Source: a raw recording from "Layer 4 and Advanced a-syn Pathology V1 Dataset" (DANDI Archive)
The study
Alpha-synuclein preformed fibrils, which seed Lewy-like aggregates, were injected into mouse primary visual cortex (V1). Neuronal calcium was then imaged in vivo, in layer 4 (Scnn1a-Cre:GCaMP8s mice, 3-6 months after injection) and at advanced pathology (Thy1-jRGECO1a mice, 11-13 months).

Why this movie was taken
It is one of many runs in that collection, not chosen for its content. Live Scnn1a-Cre:GCaMP8s mouse 1161, V1, 4 months after injection; whether it received fibrils or was a control is not stated. The run is labelled DG, read as drifting gratings; stimulus times are not stored. Two-photon imaging of GCaMP8s, mainly in layer 4 excitatory neurons: brighter when they fire; aggregates are not labelled. Left: fluorescence, fixed contrast. Right: same field, dF/F above each pixel's 30th percentile in this clip, 0% (black) to +74% (white), so decreases below baseline are not shown; fine speckle is noise, embossed edges are tissue motion. 150 frames, 0-59.6 s, about 0.4 s apart, each averaging 4 raw frames (10 Hz), which blurs fast events; excerpt of raw frames 863-1462 of 1500. Rigidly aligned, smoothed; bleaching uncorrected. Scale unknown; the picture may be rotated or mirrored.

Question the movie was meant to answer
Which cells in this field change in calcium signal during the visual stimulation run, when, and do they change together or separately?

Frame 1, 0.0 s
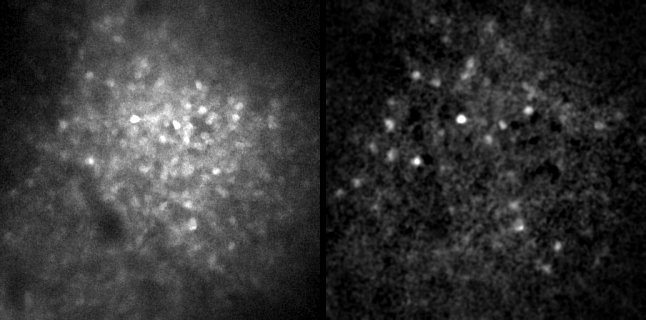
The field holds layer 4 excitatory neurons of primary visual cortex, packed as small round somata in a hazy neuropil of dendrites, axons and out-of-focus cells. The dark, unlabelled gap beside them is probably a blood vessel. From other work, these neurons receive visual drive from the thalamus and recurrent input from their neighbours, while local inhibitory cells limit their firing. Spikes open voltage-gated calcium channels, and GCaMP8s brightens as it binds the calcium that enters. Mouse V1 mixes orientation preferences cell by cell, so a drifting grating should recruit scattered neurons rather than one patch. The run can show how this circuit responds, and the wider study asks whether alpha-synuclein aggregates disturb it, but this animal's treatment is unknown and no aggregates are visible.

The clip opens mid-run with the network sparsely active. About a dozen or more separated somata stand above their own baselines, a few strongly, while most neighbours and the neuropil stay near baseline. Several other cells have bright fluorescence but little dF/F, which fits high indicator expression, or steady calcium, rather than a fresh response. The active cells are probably tuned to a current or recent stimulus, or firing spontaneously; without stimulus times, one frame cannot separate these.

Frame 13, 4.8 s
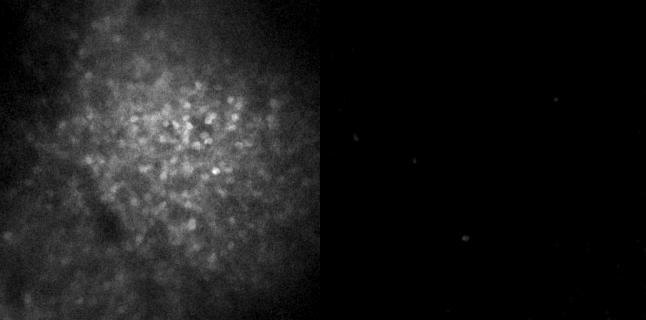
The active ensemble winds down over three to four seconds, cell by cell rather than all at once. The two strongest neurons at the start, a central one and one nearer the vessel-like gap, hold most of their signal above the surrounding tissue until about 2 s and fall to half or less by 3.6 s. Others join late: one brightens by 0.8 s and soon fades, one toward the field's edge is clearest at 1.6-2.4 s, and one deeper in the lower field appears at 2.4 s and is the clearest survivor now. Such staggered timing suggests separate firing histories on top of a shared decline, probably as a stimulus ended or adaptation and inhibition reduced firing. Declines lasting seconds probably include tapering spikes, since GCaMP8s decays faster than this after brief firing. The pattern of less active cells also drifts over these first seconds, so a settling focal plane may carry part of the decline.

The near-total blackout at 4.0-4.8 s should not be read as silence. From 3.2 s the field loses about 20%, by a similar fraction in cell-rich tissue and at the margins, while the sharp pattern of somata largely persists. Lower illumination, or less diffuse calcium, fits this better than lost focus, and either could hide weak activity.

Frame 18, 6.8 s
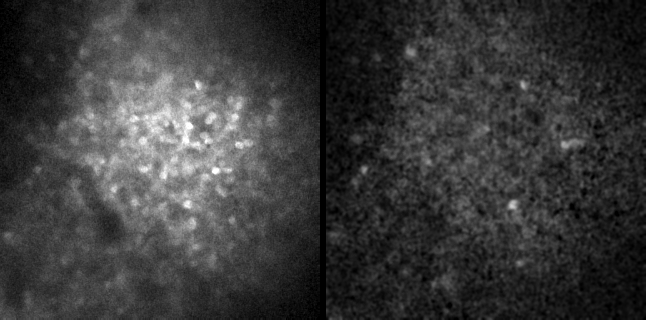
Layer 4 comes back in two steps: a few neurons first, then a broader rise with new cells joining. The clearest survivor at 4.8 s fades by 5.6 s. By then a neuron across the vessel-like gap from the dense cluster has switched on; it peaks near 6.0 s and is falling by 6.8 s. One of two adjacent somata on the opposite flank also brightens around 6.0 s and dips, and both stand out at 6.8 s. Three other separated cells emerge clearly only at 6.8 s, so recruitment is staggered but partly clustered in time.

The haze between somata recovers gradually, strongest on the gap's side, then gains another 9-11% in the cell-rich region between 6.4 and 6.8 s, against 0-3% at the gap-side margin. Shared drive, perhaps a grating onset or an arousal change, could load calcium into many dendrites and axons while pushing only some somata to fire strongly. The slow part may instead be illumination recovering from the earlier dimming, so the new somata are firmer evidence of activity than the haze.

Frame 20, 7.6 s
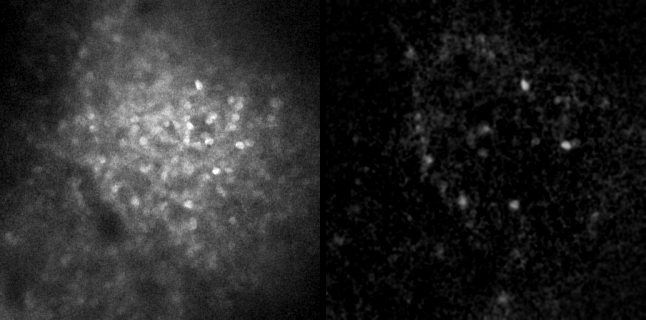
A small, scattered set of layer 4 neurons keeps firing or newly joins while the shared haze collapses. The upper soma that appeared at 6.8 s strengthens through 7.6 s, and one of the two adjacent somata on the flank peaks higher at 7.2 s and stays bright as its partner fades. The lower neuron is strongest at 7.2 s, then eases. At least two neurons on the vessel-like gap's side of the cluster emerge at 7.2 s, and one of them is clearly stronger at 7.6 s. Meanwhile the neuron across the gap fades out. Such opposite trends in nearby cells point to individual tuning or spike timing, probably within one shared period of drive.

The haze falls mainly between 7.2 and 7.6 s, by about 5-11% in every part of the field, and the sharp pattern of somata stays as similar as between any two neighbouring frames. A focus shift is therefore unlikely. Such an even fall fits illumination, or calcium dropping in neuropil across the whole field, so neuropil drive remains possible but unproved. The somata that rise against the fall are the safest responders.

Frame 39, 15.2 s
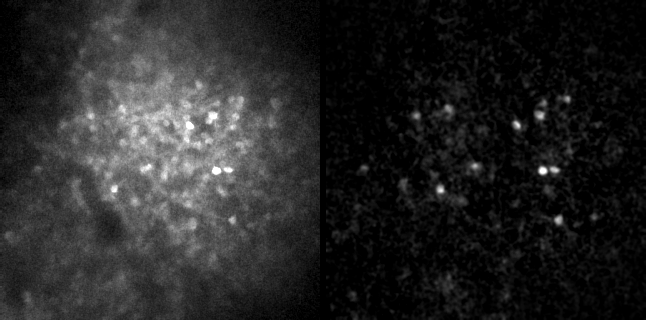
Layer 4 hands activity from one sparse set of neurons to another. By 8.8 s most of the 7.6 s group has faded under another field-wide dimming. Only the upper soma stays clear, and it then declines until it is lost by 15.2 s. A different adjacent pair from the one noted earlier switches on: one member is faintly up at 11.2 s, then both jump within a single 0.4 s step at 12.8 s and are still active at 15.2 s. Calcium held this long implies continued spiking, and their joint onset suggests shared input or similar tuning, though their proximity alone does not show that they are connected.

Others follow separate schedules. A neuron at the cluster's upper flank peaks near 14.0 s and then weakens, while a central one dips at 14.0 s and returns. Several scattered somata strengthen or newly stand out by 15.2 s, as a new stimulus might cause.

The 10.0 s haze rises across the whole field without altering the sharp cell pattern, so it is probably illumination or diffuse calcium rather than focus. The 12.8 s haze favours the cell-rich region and could partly be neuropil drive. By 15.2 s it has faded, making these somata firmer responders.

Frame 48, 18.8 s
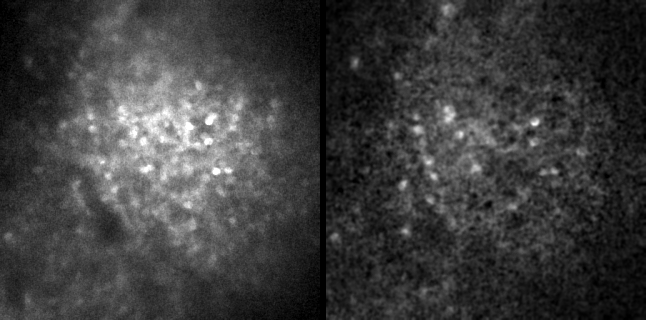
Layer 4 begins another handover, as the adjacent pair that dominated the last interval winds down and neurons on the vessel-like gap's side of the cluster take over. The pair stays strong through 16.8 s and weakens from about 17.2 s. The initially stronger soma drops faster and is close to the surrounding haze by 18.8 s, while its partner leads at 18.4 s and still keeps roughly two thirds of its earlier signal. The field re-brightens as the stronger one falls, so its calcium probably did decline as spiking tapered. This fits shared input with individual spike histories.

Recruitment is staggered. A soma beside the gap, faint at 15.2 s, is strong by 16.4 s and persists, just as the lower neuron prominent at 15.2 s fades. An upper neuron strengthens at 16.4-16.8 s, and its immediate neighbour is clearly up by 18.4 s. Two more gap-side somata are up at 18.4 s. Others stand out only at 18.8 s, amid haze that gains 11-14% in the cell-rich region but only 1-5% at the gap-side margin; shared drive could raise both, though added background light makes weak cells less certain. A changed stimulus could drive this turnover, but spontaneous activity remains possible.

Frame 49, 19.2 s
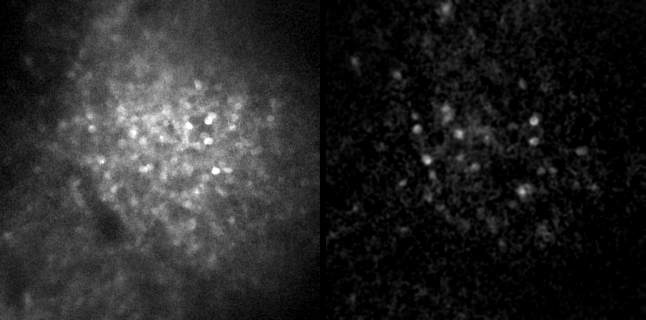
One layer 4 neuron in the lower part of the cluster joins abruptly while several gap-side and upper neurons hold their calcium. At 18.8 s its position shows little more than haze; one frame later it is among the strongest somata, with a fainter signal beside it that could be a neighbouring cell or a process. It rises while the surrounding field dims, so a fresh burst of spikes is the likeliest cause, and GCaMP8s is fast enough to report one within 0.4 s. A local focus change is less likely but not excluded.

The haze collapses everywhere within this single step, by a similar 10-14% in cell-rich tissue and at the cell-poor margins. Such an even fall is hard to explain by local neuropil activity alone, and the sharp pattern of somata is unchanged, so illumination probably contributes more than focus. The soma beside the gap remains strong, as do a central neuron and the two upper neighbours, making these firmer responders. Other gap-side somata weaken and one near the gap's lower end is nearly lost, so some of the recruitment at 18.8 s may have been brief, or lifted by the shared brightening.

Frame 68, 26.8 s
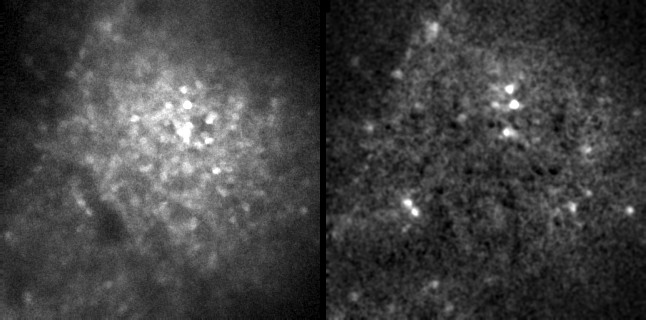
Layer 4 passes through several sparse ensembles, then a new, more strongly active group emerges between 25.6 and 26.8 s. The lower neuron that joined at 19.2 s is already lost by 20.4 s, consistent with a brief burst but not ruling out focus change. The gap-side soma outlasts it, fading by 23.2 s. At 24.4 s, two central neurons stand out strongly although the field dims, so they are firm responders. Both weaken by 25.6 s, while a neighbour active around 20-22 s returns, suggesting renewed spiking.

Two upper somata and an adjacent pair across the vessel-like gap switch on together at 26.0 s. By 26.8 s a central spot has built up beside them, along with a few weaker distant cells. This near-joint onset could reflect shared visual or arousal-related drive. However, the sharp pattern of quieter cells throughout the field changes at 26.0 s as well, so a shift of focal plane may have brought some of these neurons into view as a group. The strongest somata rise well above the haze, so some of them are probably loaded with calcium, but their shared onset is weaker evidence of shared firing.

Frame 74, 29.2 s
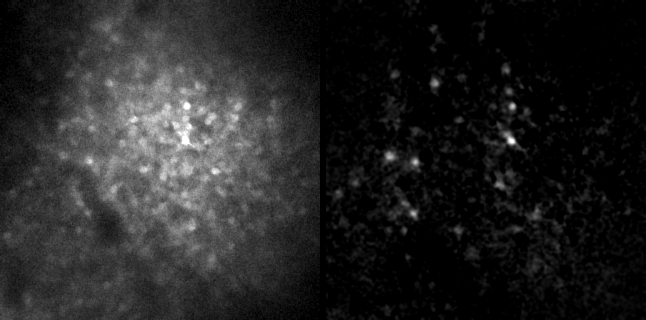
Layer 4 passes activity to a new sparse ensemble while the 26.8 s group winds down at different rates. The higher of the two upper neurons and the central spot fade from about 27.2-27.6 s while the surrounding haze persists, so falling calcium is likelier than dimming alone. The lower of the two upper neurons lasts longest and is still strong at 28.8 s. Across the vessel-like gap, one member of the pair weakens through 28.0-28.8 s while its partner stays strong to 28.8 s, so their joint onset did not mean matched spiking afterwards. A neuron near the gap's lower end is active only from about 27.6 to 28.8 s.

At 28.8 s a neuron lights up just beside the fading central spot, at the same place as one of the two central neurons bright at 24.4 s, so it is probably that cell firing again. A thin extension runs from it, probably its proximal dendrite, though the fading spot overlaps one side. Two gap-side somata and one farther up join in that same frame. All persist at 29.2 s despite the abrupt collapse of haze, making them credible responders. Their shared onset could reflect a new stimulus, but the pattern of quieter cells is still changing, so refocusing may also have helped reveal them.

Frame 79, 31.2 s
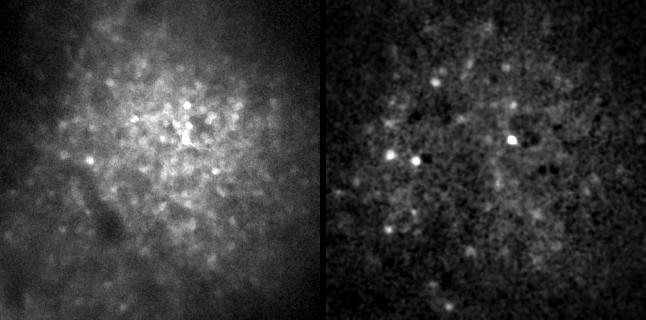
Layer 4 sustains much of the 28.8 s ensemble for about two more seconds, although its members diverge. The central neuron and two gap-side somata stay above baseline through the field-wide dimming at 29.6-30.0 s, then strengthen to 31.2 s. Calcium held this long and then climbing implies renewed or continuing spikes rather than slow GCaMP8s decay, probably during one stimulus that suits these cells. The central cell's thin extension is lost by 30.0 s while its soma stays bright, perhaps because the process left focus.

Other cells change separately. A neuron below the central one peaks near 29.6 s and fades, and one above it is strongest around 30.4 s, then weakens. Near the gap, a lower soma fades as its neighbour rises by 30.8 s, when a distant lower neuron also appears.

Widespread haze jumps only at 31.2 s, by about 11%, with dark soma-sized holes. Two of these holes lie where the adjacent pair fired at 12.8-16.8 s, so they are probably those cells at rest, or slightly out of plane, within a brighter surround. The sharp cell pattern does not change in this step, so illumination or diffuse calcium explains the haze better than refocusing.

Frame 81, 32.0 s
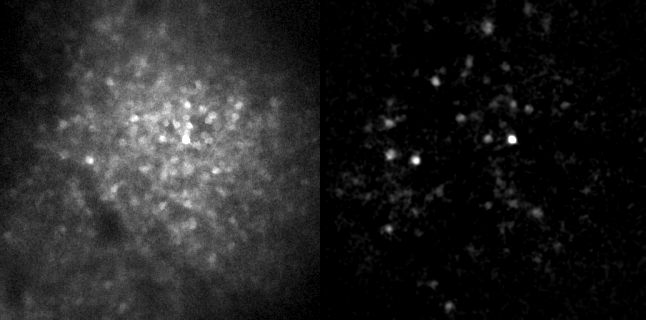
Layer 4 keeps its core ensemble active while a few more neurons join weakly. The central neuron and the brighter gap-side soma stay strong as the haze collapses at 32.0 s, so continued spiking is the likeliest reason. Their companions are less steady: the second gap-side soma and the upper neuron remain active but weaken by 32.0 s, partly with the field-wide dimming.

Two additions are clearest at 31.6 s, a soma beside the central neuron and another farther up the cluster. Both outlast the haze, as does a neuron near the field's upper margin. They are modest but credible responders, perhaps sharing the drive that sustains the core cells. A further soma near the central group stands out only at 32.0 s, as the haze lifts, so better contrast could explain it.

The haze persists through 31.6 s, then falls by about 15% in one step, at the cell-poor margins as well as in the cell-rich core, with the cell pattern unchanged. That favours illumination over local neuropil activity or refocusing for much of the 31.2 s brightening.

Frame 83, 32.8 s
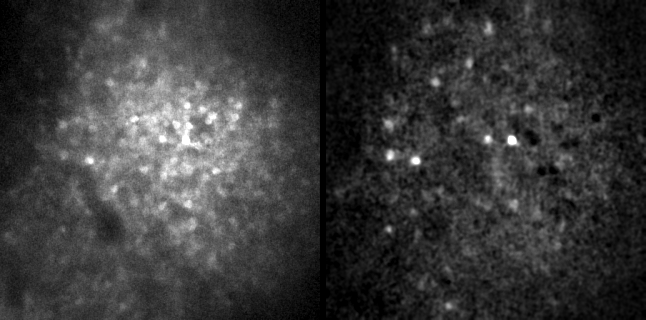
Layer 4 keeps the same sparse core firing, and one more member strengthens. The central neuron and the brighter gap-side soma hold their calcium through both frames, and the second gap-side soma also persists, making this a sustained response of several seconds, probably to one suitable stimulus. The soma beside the central neuron, still weak at 32.4 s, is much stronger at 32.8 s. It stands well above the surrounding haze, so added spiking is likely. Two small somata farther up the cluster dip at 32.4 s and recover with the field-wide brightening, so their fluctuation is poor evidence of changed firing. A lower neuron seen at 32.0 s is lost as the field brightens, so its calcium probably fell, unless it left focus.

The haze returns in one step at 32.8 s, by a similar fraction nearly everywhere and without changing the sharp cell pattern, again favouring illumination or diffuse calcium over focus. Two of the soma-sized dark holes still mark the adjacent pair of 12.8-16.8 s, so cells that fired then are at or below baseline now. They may be inactive or slightly defocused, and do not demonstrate inhibition.

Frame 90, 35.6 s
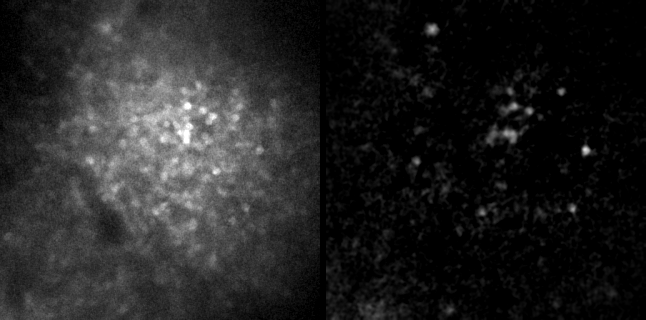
Layer 4 ends the long response of its core ensemble and hands activity to a different sparse set. The central neuron, its companion and the brighter gap-side soma remain strong through 34.8 s, extending a response of several seconds that probably needs continued spiking. All three then drop to roughly half by 35.2 s; the second gap-side soma has already weakened by 34.8 s. An adjacent pair in the upper cluster is clearest at 33.2-33.6 s and weakens before this switch.

At 34.8 s, while the old core is still bright, a soma on the flank opposite the gap, one near the upper margin, one in the lower field and one touching the central neuron join almost together. This overlap could mean that a new stimulus recruits differently tuned cells as the old drive ends. The flank and upper-margin somata outlast the field-wide dimming to 35.6 s, so they are the firmest responders. However, the sharp pattern of quieter cells changes over 34.4-35.2 s and the central signals become smeared. A shift of focal plane therefore probably produces part of this turnover, including the joint drop.

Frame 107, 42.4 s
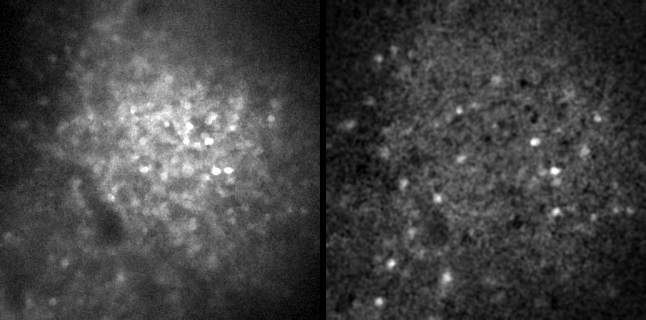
Layer 4 lets the 34.8 s recruits and the smeared central activity fade, then builds a new sparse ensemble over several seconds. The flank and upper-margin somata weaken sharply by 36.8 s and are weak by 38.0 s. Either their response was brief or the focal plane moved off them, since the pattern of quieter cells changes again at 36.4-36.8 s. By 37.2-38.0 s a lower-flank neuron and the adjacent pair seen at 12.8 s are active.

The pair's members diverge. One already has bright fluorescence at 35.6 s and gains only modest dF/F; its partner brightens by 38.0 s and climbs strongly by 41.2-42.4 s, implying renewed spiking. A soma on the cluster's gap side and one across the gap are both clear at 39.2 s and again at 41.2 s, though both look weaker at 40.0 s, when the whole field dims.

By 42.4 s a neuron above the pair is intense, and others join beside and across the gap. A new stimulus could drive this clustered onset, and the cell pattern is steady here, so refocusing is less likely. The last step of haze is stronger in the cell-rich region (9-12%) than at the gap-side margin (3-5%), so it may include neuropil calcium; the strongest somata are still the safest responders.

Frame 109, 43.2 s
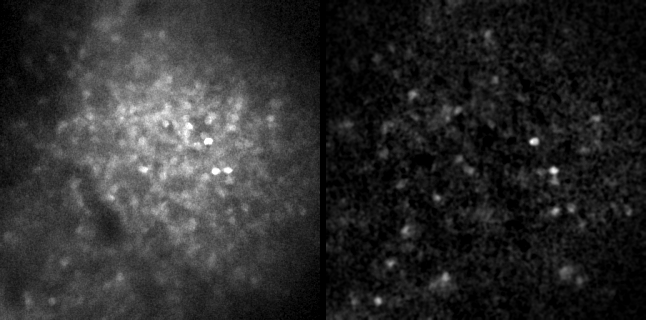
Layer 4 keeps its two strongest neurons active while the weaker members of the 42.4 s ensemble begin to diverge. The intense neuron above the adjacent pair and the pair's more responsive member barely fade as the field darkens, so continued spiking is likely. The pair's other member stays bright in raw fluorescence but its modest dF/F shrinks toward the haze. It rose much further at 12.8 s, so it can respond, and is probably firing far less than its partner now. A fainter signal just below the responsive member is clearer from 42.8 s and could be a neighbouring soma or a process.

The soma on the cluster's gap side and two across the gap weaken, partly with the general dimming. Against that trend, an upper-flank neuron appears at 42.8 s and persists, a soma bordering the gap strengthens, and a lower-field neuron emerges by 43.2 s. These are probably late recruits to the same period of drive, though some look diffuse enough to lie out of the focal plane. The haze falls mostly in the final step, by 5-11% in every part of the field, favouring illumination or a widely shared calcium fall over focus.

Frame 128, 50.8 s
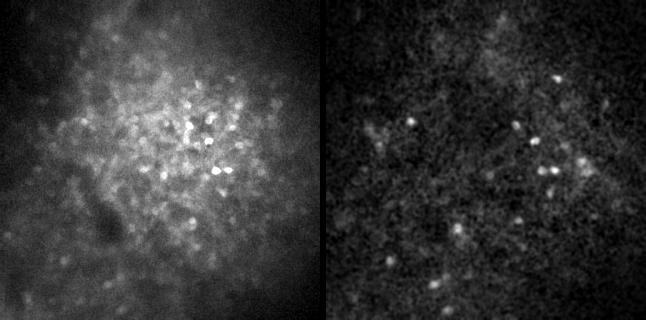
Layer 4 replaces its 42-43 s ensemble with a new sparse group, then brings some of the earlier cells back. The intense neuron above the adjacent pair fades almost to baseline by 47.2 s, while the pair's responsive member peaks near 45.6 s and has weakened by 48.4 s. Two separated lower-cluster neurons switch on in the same 0.4 s step at 46.0 s, and rise and fall almost in parallel to the end of this interval. Because the pattern of quieter cells is steady, this is strong evidence of shared timing, from common drive or similar tuning. By 48.4 s, a neuron on the cluster's upper gap-side flank and another just below the pair have clearly joined; both are strong through 49.6 s.

At 50.8 s these cells weaken, the two lower ones most, as the intense neuron, both pair members and a soma above them brighten. Another soma beside the gap and a group on the opposite flank also appear. With the focal pattern unchanged, this return suggests renewed spiking, perhaps because a stimulus suiting the same cells recurs. The pair's second member now reaches about 50% dF/F, so the two cells are active together again.

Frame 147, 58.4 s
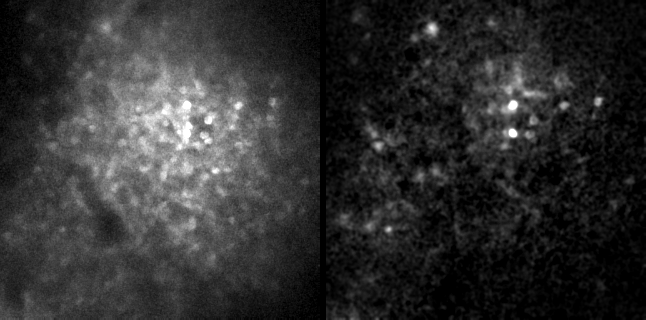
Layer 4 narrows its activity to one persistent neuron, then hands over to a new central group. The intense neuron above the adjacent pair peaks around 52.0 s, dips partly by 54.4 s, and is bright again by 55.6-56.0 s, so it probably fires in repeated bouts. The pair again diverges, its second member fading first and the responsive one down to about half by 54.4 s. A lower-flank soma peaks only near 54.4 s.

At 56.4 s two central somata come up, and by 57.2 s they are strongly active while the intense neuron is nearly lost. A patch of haze and branching streaks surrounds them. Unlike the earlier field-wide haze, it is local, so it may be calcium in dendrites and nearby neuropil, though scattered light could contribute. Both somata hold through 58.4 s, as a distant upper soma strengthens and several flank cells join.

A new stimulus could cause this turnover. But the pattern of quieter cells changes across the field in the same step, more sharply than anywhere else in the clip so far, and the lower field darkens. A shift of focal plane therefore probably contributes to both the new group's appearance and the old one's loss.

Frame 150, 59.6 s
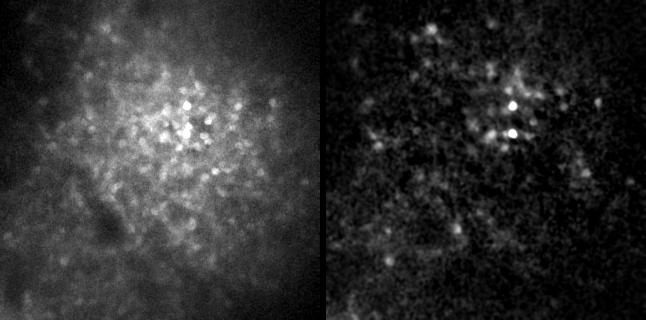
Layer 4 keeps its two central neurons strongly active to the end of the clip while the weaker members around them turn over. Both somata have stayed bright since 57.2 s, which implies continued spiking, although they saturate the dF/F scale and could be rising or falling unseen. The branching streaks above them are clearest at 58.8 s and persist as the haze falls at 59.6 s. They are therefore probably dendrites, and calcium-loaded if they are not simply brought into view by the focal shift near 56.4 s; which cell they belong to is unclear.

A soma beside the lower central neuron and one at the vessel-like gap's lower end are up at 58.8 s, strengthen at 59.2 s and remain. A lower-flank soma joins at 59.2 s. Meanwhile two upper-flank somata and one or two small neighbours of the central pair weaken, against the rising haze at first, so their calcium probably fell.

Across the clip, neurons fire in sparse, partly overlapping groups whose members mostly start and stop separately. The largest exchanges, near 26, 35 and 56 s, coincide with changes in the pattern of quieter cells and so partly reflect a moving focal plane. The rest could come from shared visual drive plus individual tuning, but stimulus times would be needed to test it.

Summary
Layer 4 excitatory neurons, probably driven by thalamic input and recurrent neighbours and restrained by local inhibition, admit calcium when they spike, which GCaMP8s reports. Here they fire in sparse, scattered groups that replace one another over seconds.

The opening group winds down by about 4 s, and new cells join at 6-7.6 s. An adjacent pair switches on together at 12.8 s and stays strong to about 17 s, before gap-side neurons take over by 18.8 s. A mixed group appears at 26.0-26.8 s. A central neuron and gap-side somata then hold their calcium from 28.8 to 34.8 s and drop by 35.2 s, as a brief set of recruits appears. One member of the earlier pair returns by 38-42 s, joined by an intense neuron above it that fires in bouts until about 56 s. Two lower-cluster neurons switch on together at 46.0 s. Two central neurons dominate from 57.2 s to the end.

Two other processes overlie this. The whole field brightens and dims, by up to about 17% between frames and by similar fractions in cell-rich and cell-poor tissue, without losing its sharp cell pattern. Illumination or diffuse calcium fits this better than focus, and a spontaneous-activity run from another mouse shows smaller swings of the same kind, so gratings are not needed for them. Separately, the pattern of quieter cells drifts over 0-3 s and changes near 26-29, 34.4-37 and 56.4 s, probably as the focal plane moves.

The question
Partly answered. Individual neurons clearly change, mostly separately within loosely shared periods, and no synchronous somatic wave crosses the field. The best evidence for shared timing comes where the focal pattern is steady: the adjacent pair jumps within one 0.4 s step at 12.8 s, and two separated lower neurons start in one step at 46.0 s and then vary almost in parallel (r = 0.98 over 44.8-53.6 s). Yet the same adjacent pair diverges at 42.4 s, when only one member is strong.

Some group events are less secure. The joint onset at 26.0 s, the joint drop of central and gap-side neurons at 34.8-35.2 s and the central onset at 56.4 s all coincide with focal changes, and across the clip more cells switch when that pattern changes. Axial shifts of several microns are known in awake two-photon imaging of V1 and can distort apparent activity relations (PMC7318612).

The movie cannot show whether gratings caused these changes, because stimulus times are missing. It also cannot show an effect of alpha-synuclein.

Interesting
1. Some neurons reappear in the same company: two gap-side somata are bright at both 0.0 and 31.2 s. This could be a repeated stimulus or a recurring ensemble, but the pattern of quieter cells also returns between these times, as it would if a focal plane came back. One upper-margin soma likewise brightens near 27, 35 and 57-59.6 s, close to the focal changes. Confidence in a recurring ensemble is low. Align all 1500 frames to stimulus and motion records, and repeat with volumetric imaging or a calcium-independent marker.

2. Adjacent neurons sometimes share activity and sometimes diverge (15.2 versus 42.4 s), while two separated ones track each other at 46-53 s. They may share some input but differ in tuning or adaptation. I am moderately sure of both, since the focal pattern is steady then. Measure tuning curves and trial-to-trial correlations; paired recordings would test connection.

3. Branching streaks near the central neurons at 57.2-59.6 s may be calcium-loaded dendrites, from back-propagating spikes or local input. Confidence is low, since their parent cell is unclear and they appear with a focal change. Sparse labelling with fast soma-dendrite imaging and a structural marker would test this.

